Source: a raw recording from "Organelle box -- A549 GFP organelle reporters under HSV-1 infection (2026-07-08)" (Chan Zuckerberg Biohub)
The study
Live A549 human lung adenocarcinoma cells, each well carrying one GFP-tagged organelle marker, are filmed uninfected or infected with mCherry-tagged herpes simplex virus 1 at MOI 3, on a spinning-disk confocal every 3 h.

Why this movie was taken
It is one of 18 uninfected control fields filmed with this marker (wells A3, D3), for comparison with 32 infected fields (wells B3, C3). Four panels show one field. Top left: GFP-TOMM70, mitochondrial outer membrane, maximum projection that may not span the cells' whole depth. Top right: label-free phase, one plane. Bottom left: the virus's mCherry channel, one plane; no virus was added to this well. Bottom right: Hoechst (DNA), one plane. Seven frames, at 0, 3, 6, 9, 12, 15 and 18 h after virus was added to the infected wells; 0.351 µm per pixel. Fluorescence is reduced in size, with fixed contrast and gamma 0.7; the brightest parts can saturate. Bleaching, drift and focus are not corrected. Cells can move, divide or detach unseen between frames. Fields of one well may overlap and are not independent replicates. The field was not chosen for what it shows and may be uneventful.

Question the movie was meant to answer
Without virus, how do the mitochondria, nuclei and overall appearance of these cells change, if at all, over 18 h?

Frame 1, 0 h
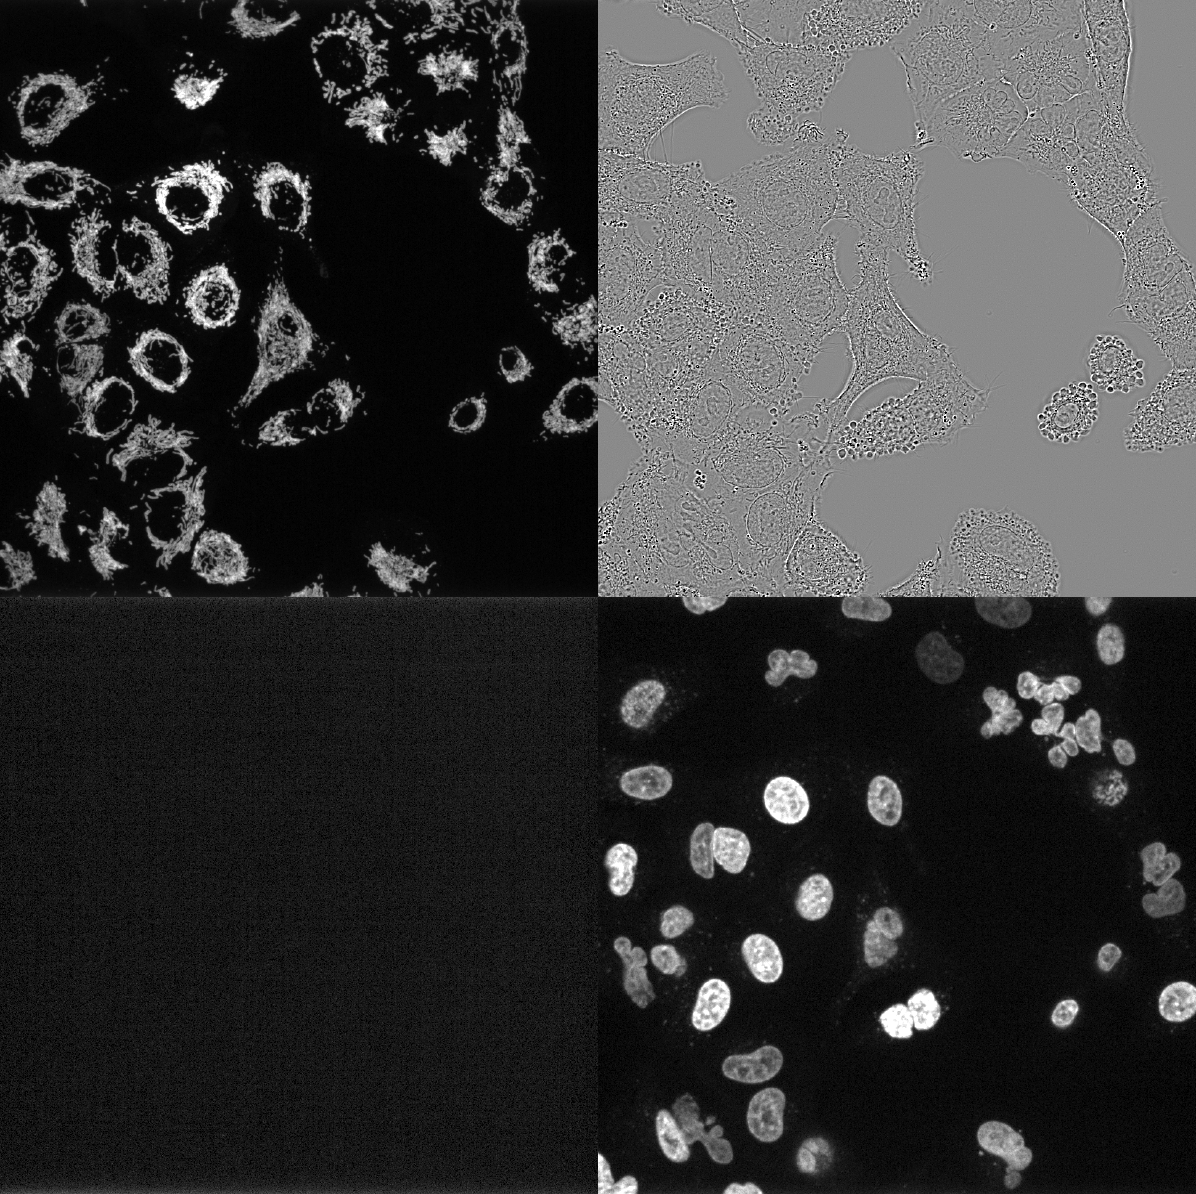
These are A549 cells, a lung adenocarcinoma line that grows as a flat, migratory epithelial sheet. TOMM70 sits in the mitochondrial outer membrane as a receptor for imported proteins, so GFP-TOMM70 outlines the organelles but does not report membrane potential or ATP output. Mitochondria normally fuse, divide and travel along microtubules, and HSV-1 is known to disturb them in infected cells (PMC8609356, PMC11045090). This well shows what 18 h of culture and imaging does without virus, and its mCherry channel holds only background.

The cells are attached and mostly spread, in a patchy layer that leaves about 28% of the field open. Their mitochondria form dense perinuclear rings of short threads and grains, with sparser pieces reaching outward, so the network is neither collapsed nor uniformly fragmented.

Many nuclei are smooth ovals with textured chromatin, but several, especially a cluster in the upper-right group, are split into lobes. Earlier faulty mitoses could do this, but so could incomplete flattening: in other cells nuclei are wrinkled after mitosis and smooth out as the cell spreads (PMC12910434). One nucleus nearby has clumped chromatin, which could be prophase or early damage. Two small, isolated cells are ringed by vesicle- or bleb-like granules, yet keep intact nuclei and mitochondrial rings. Their nuclei match at about 65–70 µm², against a median near 190 µm² for smooth, separate nuclei, so they may be newborn sisters that have yet to spread, or poorly spread or stressed cells. None of these features can be viral.

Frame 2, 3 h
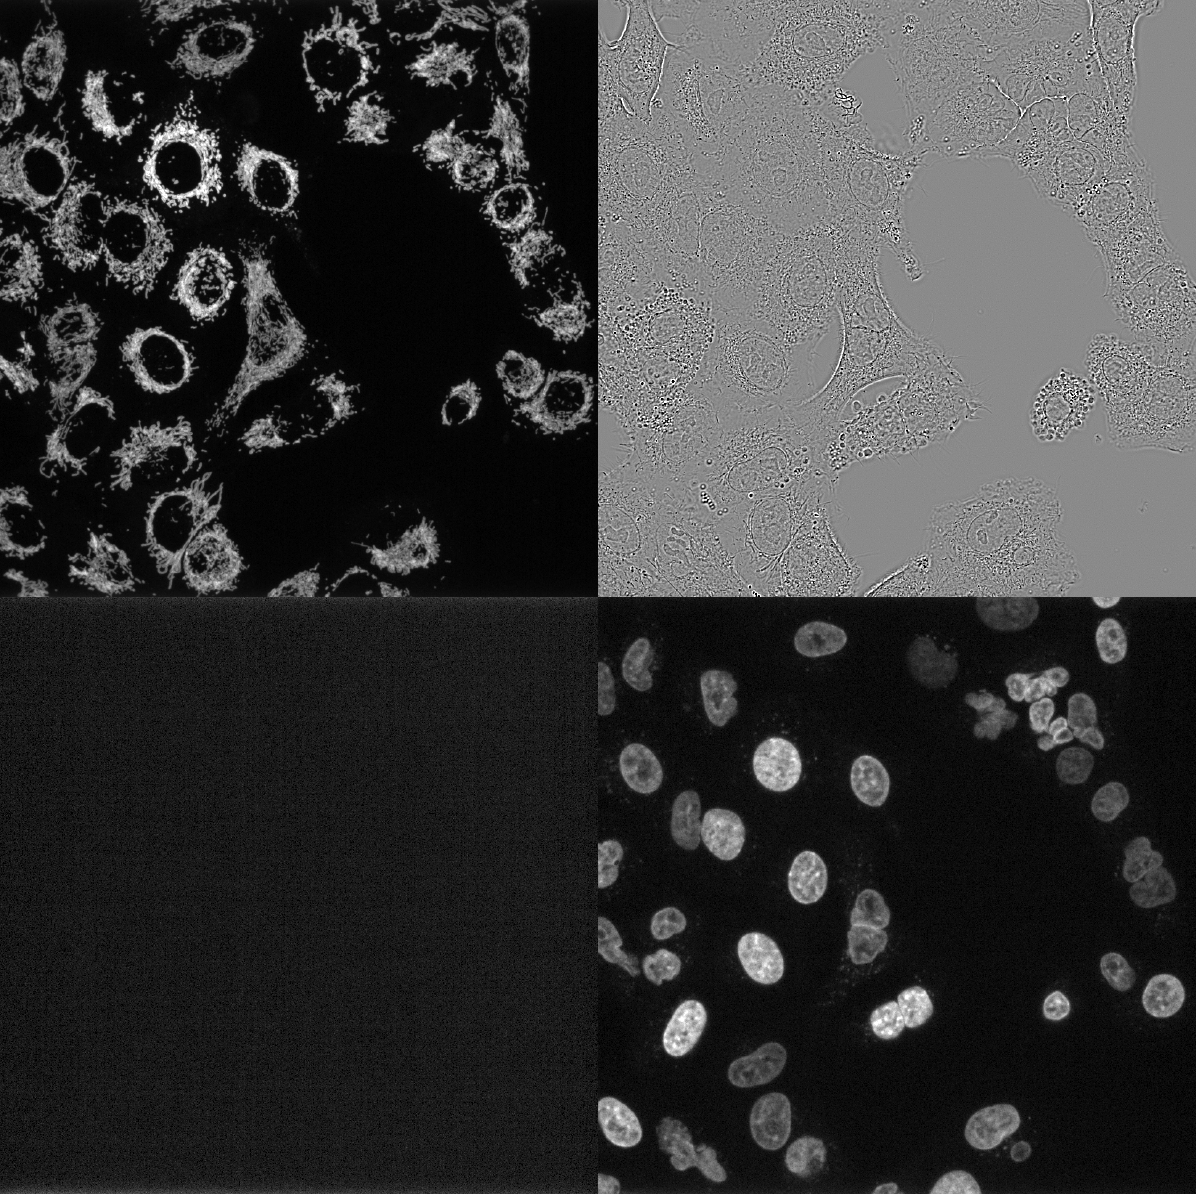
The cells are still spreading and moving, which suggests recovery from handling or recent plating rather than decline. Migrating cells have closed most of the open ground in the upper-left sheet, open ground over the field has fallen from about 28% to 22%, and the large lower-right cell has lost most of its granular rim and extended a flat margin. One of the two small granular cells now has a broader body, a nucleus grown from about 64 to 107 µm² and a wider mitochondrial ring beside its neighbour, so it was probably unspread rather than dying; the other remains compact.

The clumped nucleus is gone, and two smooth, similar-sized nuclei (about 135 µm² each), each with a mitochondrial ring, now lie there. This favours prophase followed by an unseen division over early damage, although neighbouring nuclei could have shifted.

Mitochondria remain perinuclear, with no general fragmentation or collapse. Many nuclei give less Hoechst signal, probably from flattening, dye loss or bleaching, since their outlines stay intact. Some lobing is reversible: the four-lobed nucleus of an upper-left cell is now probably the larger, bean-shaped one in the cell that crept into the gap. The upper-right lobed nuclei persist, and the large lower-right cell's nucleus now has a separate-looking fragment, possibly a micronucleus, although a bridge could lie out of plane.

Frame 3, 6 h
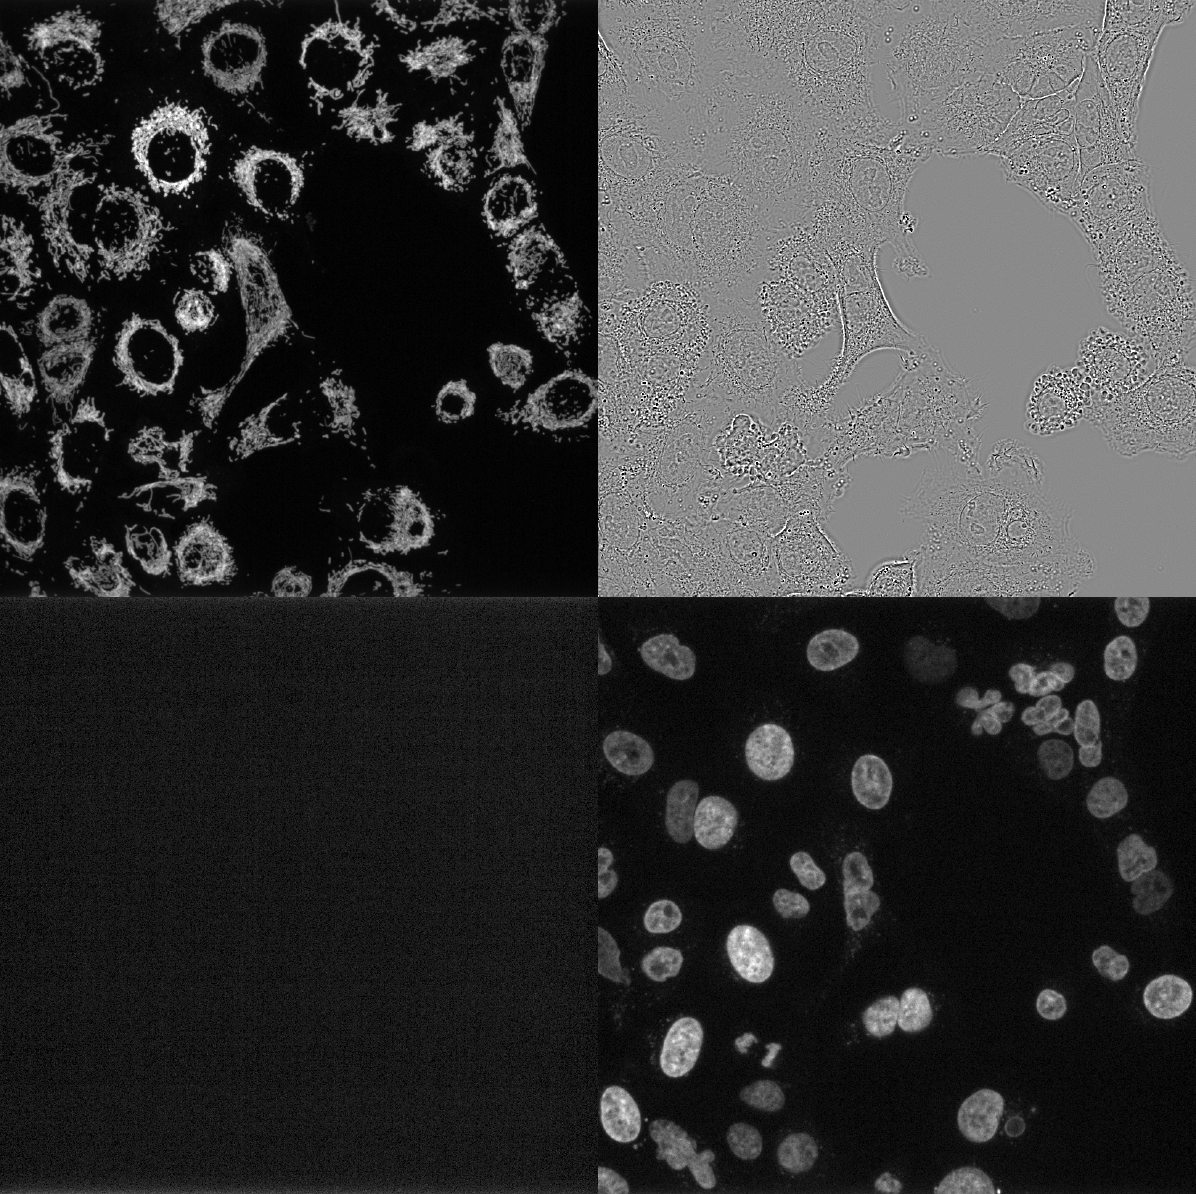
The cells are still cycling, which fits a living control. One cell is caught in late anaphase or telophase: two small, condensed chromosome masses lie apart inside a blebbing, pinched cell body, and its mitochondria are being shared between two joined lobes. Farther into the sheet, beside the elongated cell at the open ground, a bright oval nucleus of about 200 µm² has been replaced by two of about 90–100 µm², each with its own compact mitochondrial cluster, so that cell probably divided unseen. A similar replacement just below the telophase pair (about 250 µm² giving two of 105–113 µm²) suggests a third division, though neighbours have also moved.

Mitochondria are often cut up by DRP1 in mitosis and refuse from telophase onward (PMC8595210). The telophase cell already holds curved threads, so any such fragmentation was partial or is reversing; elsewhere the network remains threadlike.

The suspected micronucleus persists as a faintly rimmed body in its own gap within the mitochondria, strengthening that reading.

The small granular pair now touch, and the one that had broadened is rounder and more granular again, so its recovery was not sustained. The telophase cell and the new pair beside the elongated cell carry the same beaded rims, so this texture also marks normal cells that have just divided and not yet respread.

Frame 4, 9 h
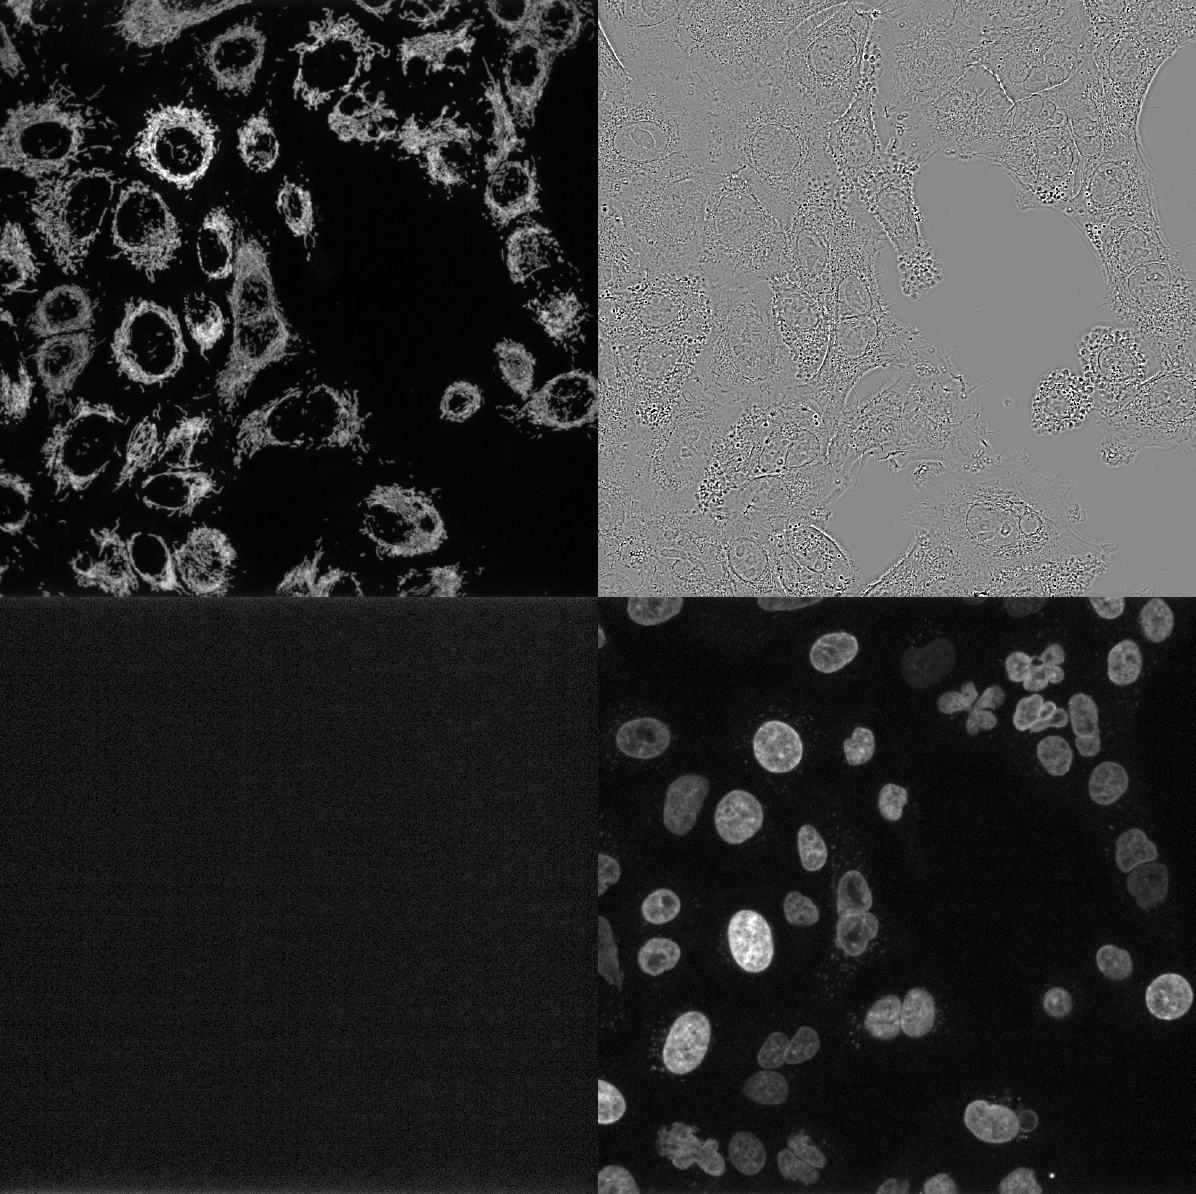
The control cells are still proliferating, and the division caught at 6 h has finished. Its two condensed chromosome masses are now small, smooth oval nuclei lying side by side, each with its own mitochondria stretched into threads, so chromatin has decondensed and any mitotic fragmentation has been reversed. Beside the open ground, one nucleus of about 210 µm² has been replaced by two of about 100 µm² with separate mitochondrial rings, probably another unseen division; these daughters too have beaded rims. The earlier daughter pair has moved apart, and its compact mitochondrial clusters have opened into a ring and a crescent as the cells respread.

The elongated cell beside the gap looks binucleate: its two abutting nuclei, paired since the start, share one continuous mitochondrial network that runs around both and between them. Another pair of touching nuclei is less clear, because its mitochondria form two groups on opposite sides, which could belong to one binucleate cell or two closely pressed sisters.

A round nucleus near the lower edge, which already showed a dark cleft at 0 and 3 h, is now split by a narrow groove into two apposed masses inside one mitochondrial shell; folding, binucleation or a late division could explain it. The suspected micronucleus now abuts its main nucleus, while the granular pair remains granular with intact nuclei and mitochondrial rings.

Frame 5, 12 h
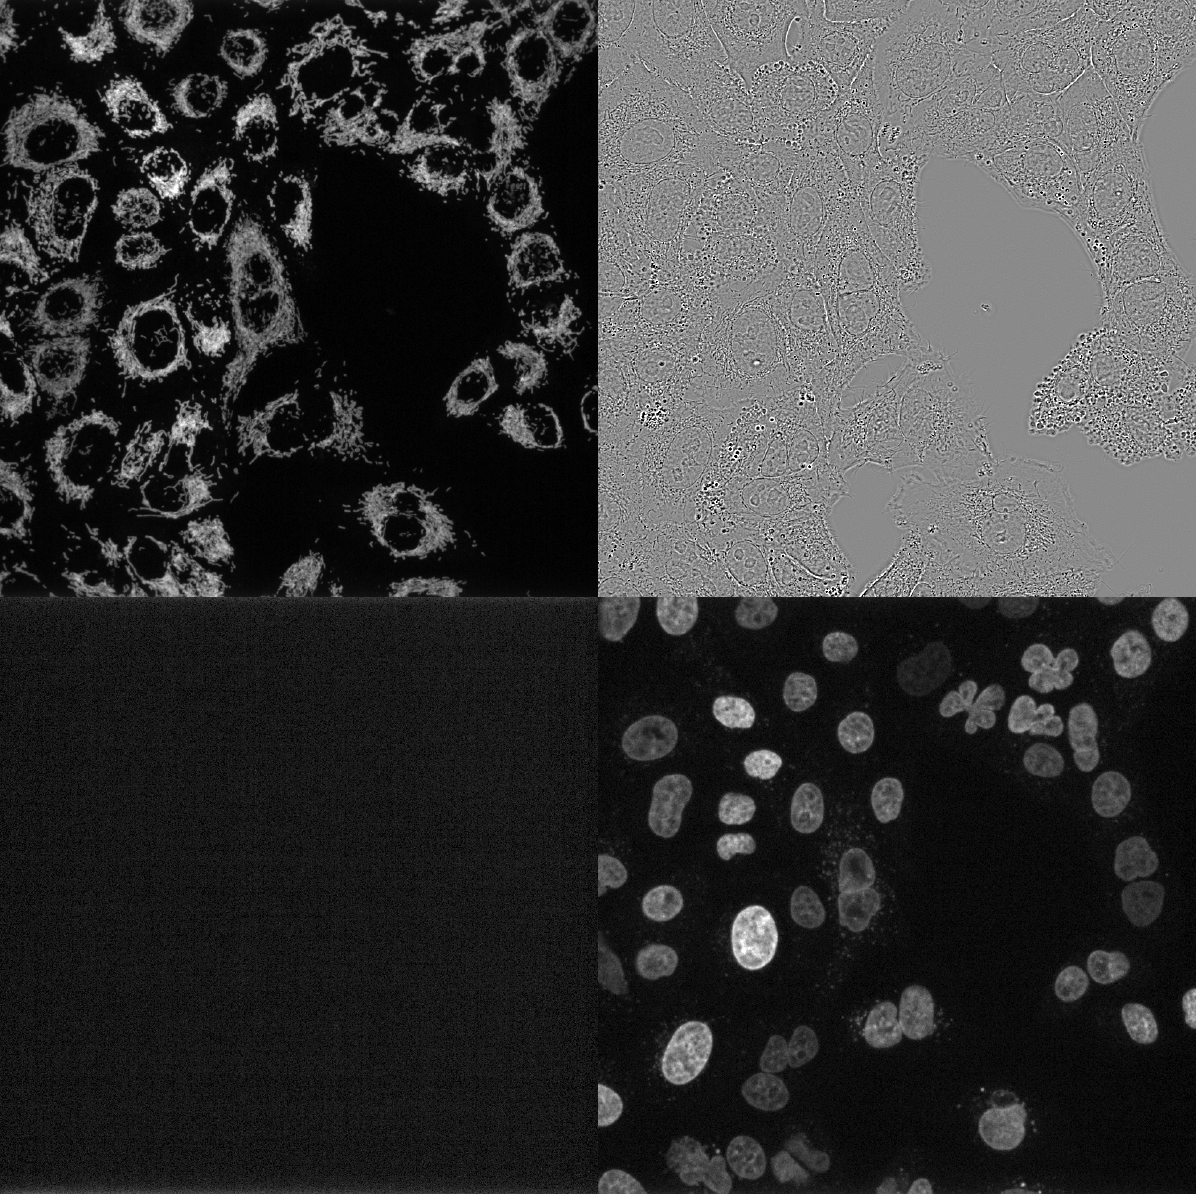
The control cells are proliferating briskly, with a cluster of divisions in this interval. In the upper-left sheet, two large round nuclei (about 240–255 µm²) have each been replaced by a pair of smaller, brighter ones (about 80–130 µm²), one still indented, as fits recent nuclear reassembly. The more strongly TOMM70-labelled parent is succeeded by two strongly labelled daughters and the dimmer one by two dimmer daughters, so each pair probably inherited its parent's mitochondria. An oval nucleus above them, and a round one beside the granular pair, were probably also replaced by daughters. Mitosis itself fell between frames. The daughters' mitochondria are already compact rings of grains and short threads.

The granular pair has flattened into one continuous granular patch with its neighbours, and the compact cell's mitochondrial ring has widened, so its shape was reversible and it was not dying.

Nuclear lobing proves mixed. The upper-right multilobed nuclei persist without dividing and have opened into flatter petals, but two touching nuclei at the right margin, lobed or indented at 0 h, are now smooth. At the lower edge, the split nucleus now probably belongs to two cells, since each half has its own mitochondrial group and a sharp border runs between them. The suspected micronucleus has shifted around its main nucleus but remains a separate, faintly rimmed body.

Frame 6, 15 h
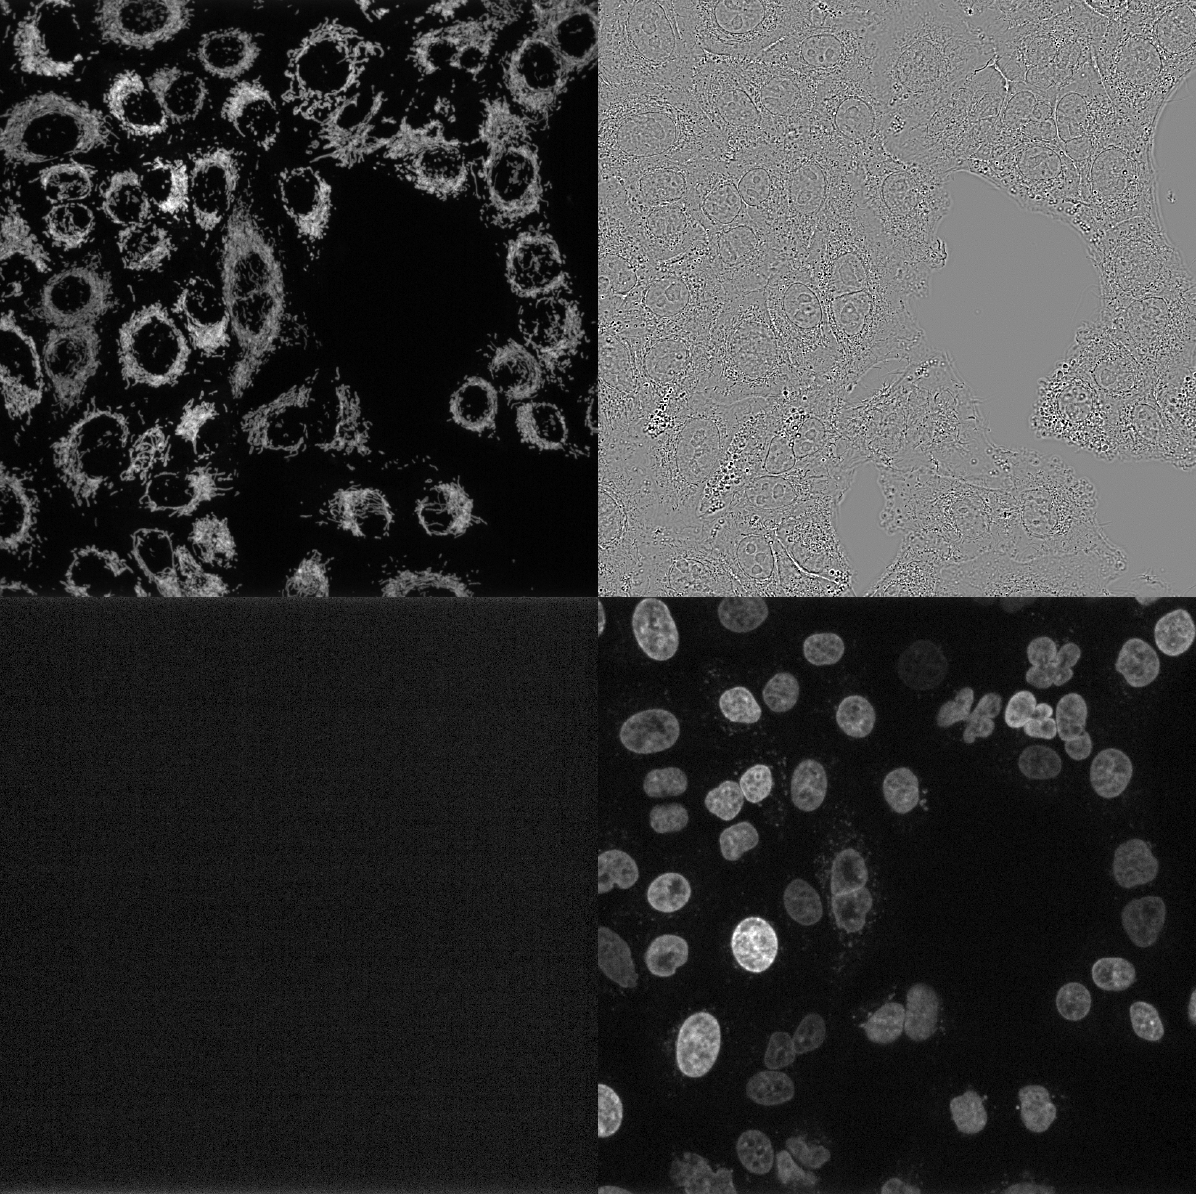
The control cells are still dividing, and the large cell with the suspected micronucleus has now probably divided too. Where it held one main nucleus, two smaller, similar-sized nuclei (about 140–160 µm²) lie well apart, each with its own group of mitochondrial threads, so the extra DNA did not block mitosis. The rimmed body is no longer visible; it may have joined a daughter nucleus, dispersed or left the focal plane. In the upper-left sheet, a bean-shaped nucleus of about 240 µm² has likewise given way to two of about 100–120 µm² with separate rings of curved mitochondrial threads.

The daughters born by 12 h nearby have shifted apart, and their mitochondria have opened into wider rings and crescents as they respread. The granular patch is also flattening, with granules now mostly confined to one side, which further favours reversible stress or poor spreading.

The upper-right lobed nuclei persist. The one shaped like an open flower still has its lobes joined through a narrow waist, which suggests a single folded nucleus rather than one breaking up, and its mitochondria remain threadlike.

